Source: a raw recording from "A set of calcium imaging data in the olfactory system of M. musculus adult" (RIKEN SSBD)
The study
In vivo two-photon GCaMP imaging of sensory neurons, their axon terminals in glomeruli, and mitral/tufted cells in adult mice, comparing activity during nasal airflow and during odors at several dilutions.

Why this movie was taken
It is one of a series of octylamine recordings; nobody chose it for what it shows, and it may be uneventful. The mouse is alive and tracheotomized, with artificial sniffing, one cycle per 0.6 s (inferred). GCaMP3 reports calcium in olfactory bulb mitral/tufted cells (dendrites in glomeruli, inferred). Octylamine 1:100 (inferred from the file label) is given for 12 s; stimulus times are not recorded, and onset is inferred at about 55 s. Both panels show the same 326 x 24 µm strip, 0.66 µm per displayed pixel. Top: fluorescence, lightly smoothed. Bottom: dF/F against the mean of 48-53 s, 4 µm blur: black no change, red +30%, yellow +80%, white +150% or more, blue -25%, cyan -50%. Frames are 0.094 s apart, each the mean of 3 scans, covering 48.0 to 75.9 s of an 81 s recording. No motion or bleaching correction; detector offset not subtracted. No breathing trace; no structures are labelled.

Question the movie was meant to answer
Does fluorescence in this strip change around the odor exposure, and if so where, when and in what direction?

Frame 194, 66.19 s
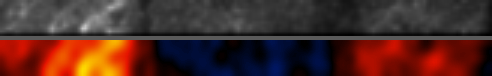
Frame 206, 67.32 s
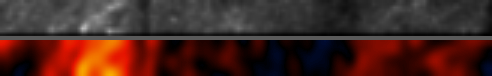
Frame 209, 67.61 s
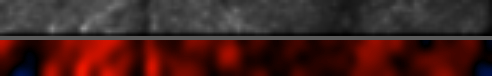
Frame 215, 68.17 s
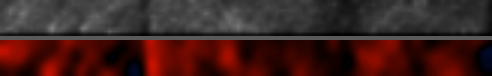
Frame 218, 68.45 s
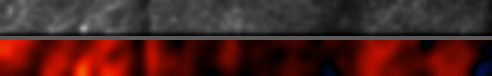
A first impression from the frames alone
The sniff-phase relation between two neighbours flips from nearly in step during odor to opposite after it. Seen, using peak times in the notes: during late odor the middle glomerulus peaks with the near tufts (about 65.3-65.4, 66.0, 66.6 and 67.1-67.2 s). After odor it peaks in their troughs (middle at 71.1, 71.7, 72.3, 72.9, 73.5 and 74.0 s; near tufts at 71.4, 72.0, 72.6, 73.2 and 73.7 s). That is a change of about half a cycle and needs no breathing trace, because the two are compared with each other. Inference: extrapolating a cycle of about 0.6 s suggests that both trains may have shifted, so the after-odor pulses may use a different sniff phase or mechanism from the odor response. Alternatively, spilled light from the bright neighbour imposed the earlier in-step rhythm and hid the middle's own phase. The notes mention both relations but do not connect them as a switch.

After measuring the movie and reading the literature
Quieted glomerulus shifts its sniff timing after odor
In four of four trials from one strip of mouse olfactory bulb, a glomerulus that an odor dims kept pulsing weakly with each artificial sniff, and when the odor ended its pulses moved by about 0.4 of a cycle, from briefly in step with the nearest part of its excited neighbor to nearly opposite it; the cause was not tested.

What could not be tested comes first. There is no pump or valve trace, no clean-air trial, no other odor and no second animal. The timing change below is measured; its cause is not.

A pump drives air over the nose every 0.6 s and all three glomeruli in the strip pulse with it. Octylamine strongly excites the left glomerulus and dims the middle one. The first reader saw the middle pulse with the left glomerulus's near tufts late in odor, and between their pulses afterward.

Both end states are real in 4 of 4 trials of this strip: the middle lags the near tufts by 0.05-0.11 cycle late in odor and by 0.37-0.41 after it. But they are not in step throughout odor. Early on they differ by a third of a cycle; the near tufts then slip later until they meet the middle. They were far apart before odor as well. At odor end it is the middle that moves, by +0.39 to +0.42, against +0.05 to +0.09 for the near tufts. No such middle jump occurs inside any epoch (0 of 159 overlapping comparisons; largest 0.14), and it survives splitting frames or rows and removing saturated pixels.

Some measurements cut the other way. The far tufts jump with the middle (+0.31 to +0.35), so against them there is no flip at all, and the left glomerulus does not return to its baseline phase. In trial 25, at 59-60.9 s, the rhythm fades and the two come back to similar phase with no odor, though the fits there are weak.

Spilled light fails: the middle ignored the near tufts when they swung most, and its farthest half jumps equally. In-plane motion is small. A single clock shift does not fit, because the near tufts and third glomerulus move much less; but a flow change at the valve with unequal effects remains possible, as does depth motion.

The best inference, at about even odds, is that odor imposes sniff-timed inhibition on the middle and moves its remaining rhythm earlier; on release the rhythm returns most of the way to its airflow phase. A plain sum of airflow and odor responses would look similar.

Odor-driven shifts of mitral sniff timing are known (PMC7378796), as is suppression of late glomeruli by early ones (PMC12236928). The probable source paper, on phase coding, could not be opened. What is left as possibly new is the abrupt shift of a suppressed glomerulus at odor end in one strip. Logged airflow with clean-air and other-odor trials would decide whether it is neural.

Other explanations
1. Sum of an airflow response and an odor response with different phases, without lateral inhibition (about 0.25). Fits the partial return to baseline phase; not separable here from inhibition.

2. Pump clock shift, or a flow change at the odor valve (about 0.13). For: middle and far tufts jump by similar amounts in 4 of 4 trials, and no pump trace exists. Against one common shift: near move only +0.05 to +0.09 and the third glomerulus +0.05 to +0.17 in the same trials. A flow change that affects glomeruli differently, or a shared shift of about 0.1, is not excluded.

3. Brain motion (about 0.05). Sniff-locked in-plane shifts mostly 0.0-0.3 displayed pixel, up to 0.42 in trial 25. Depth motion could not be measured.

4. Spilled light (about 0.03). When the near tufts swung most (57-61 s, 7.8 units, phase 0.73) the middle stayed at 0.05. Subtracting 2% or 5% of the near signal, or the dark gap, leaves the jump; so does using only the half farthest from the neighbor.

5. Sampling, averaging, display (about 0.02). See tried_and_rejected.

6. Waveform change, not latency: folded cycles show both peak and trough displaced, but 6.4 samples per cycle limit this.

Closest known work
Nearest opened: PMC7378796. Same: sniff-locked mitral/tufted activity in mice, odor shifting mitral sniff timing, early hyperpolarization constraining tufted timing. Differs: no neighboring-glomerulus pairs and no jump at odor end in the passages read. Left as new: the abrupt +0.4 cycle move of a suppressed glomerulus at odor end, beside tufts that hardly move.
PMC12236928 (opened): earlier-activated glomeruli suppress mitral/tufted cells of later ones; awake, brief odors, no phase tracking after odor in the passages read.
PMC6597857 (opened): inhalation-linked suppression under artificial inhalation, also with clean air; no phase flip in the passages read.
PMC11908152 (opened): suppression of mitral/tufted glomeruli; no sniff phase in the passages read.
PMC6882960 (opened): odor phase shifts with post-inhibitory rebound, in the anterior olfactory nucleus of rats.
PMC3432043, PMC3610170, PMC3027679 (opened): no such switch in the passages read.
PMC6474342 (Economo 2016, selective inhibition among glomeruli): not open; may be nearer.

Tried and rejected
Could processing have made it? Raw 28 Hz scans were not available; each frame averages 3 scans and the top panel is lightly smoothed. Both act identically on all columns, so neither can move one region and not another. Even-only and odd-only frames agree (8 of 8), as do top and bottom rows (8 of 8). The gray panel was used, so the dF/F baseline plays no part. Assumed period 0.597-0.603 s: no effect. Saturation: excluded pixels, phases unchanged. Excerpt: the main movie stops at 75.9 s with the new relation still present. Frozen frames: none in three movies; 14 identical consecutive pairs near 39-40.5 s in trial 25, a gap that hides its odor onset, excluded.
Spill subtraction, motion fit and column phase map do not remove the jump. In a running comparison across all times, large middle changes clustered at odor end, with others around odor onset, where windows straddle the transition; none inside an epoch.
Rejected: the idea of a two-state switch between the pair, since the near tufts slide through odor.

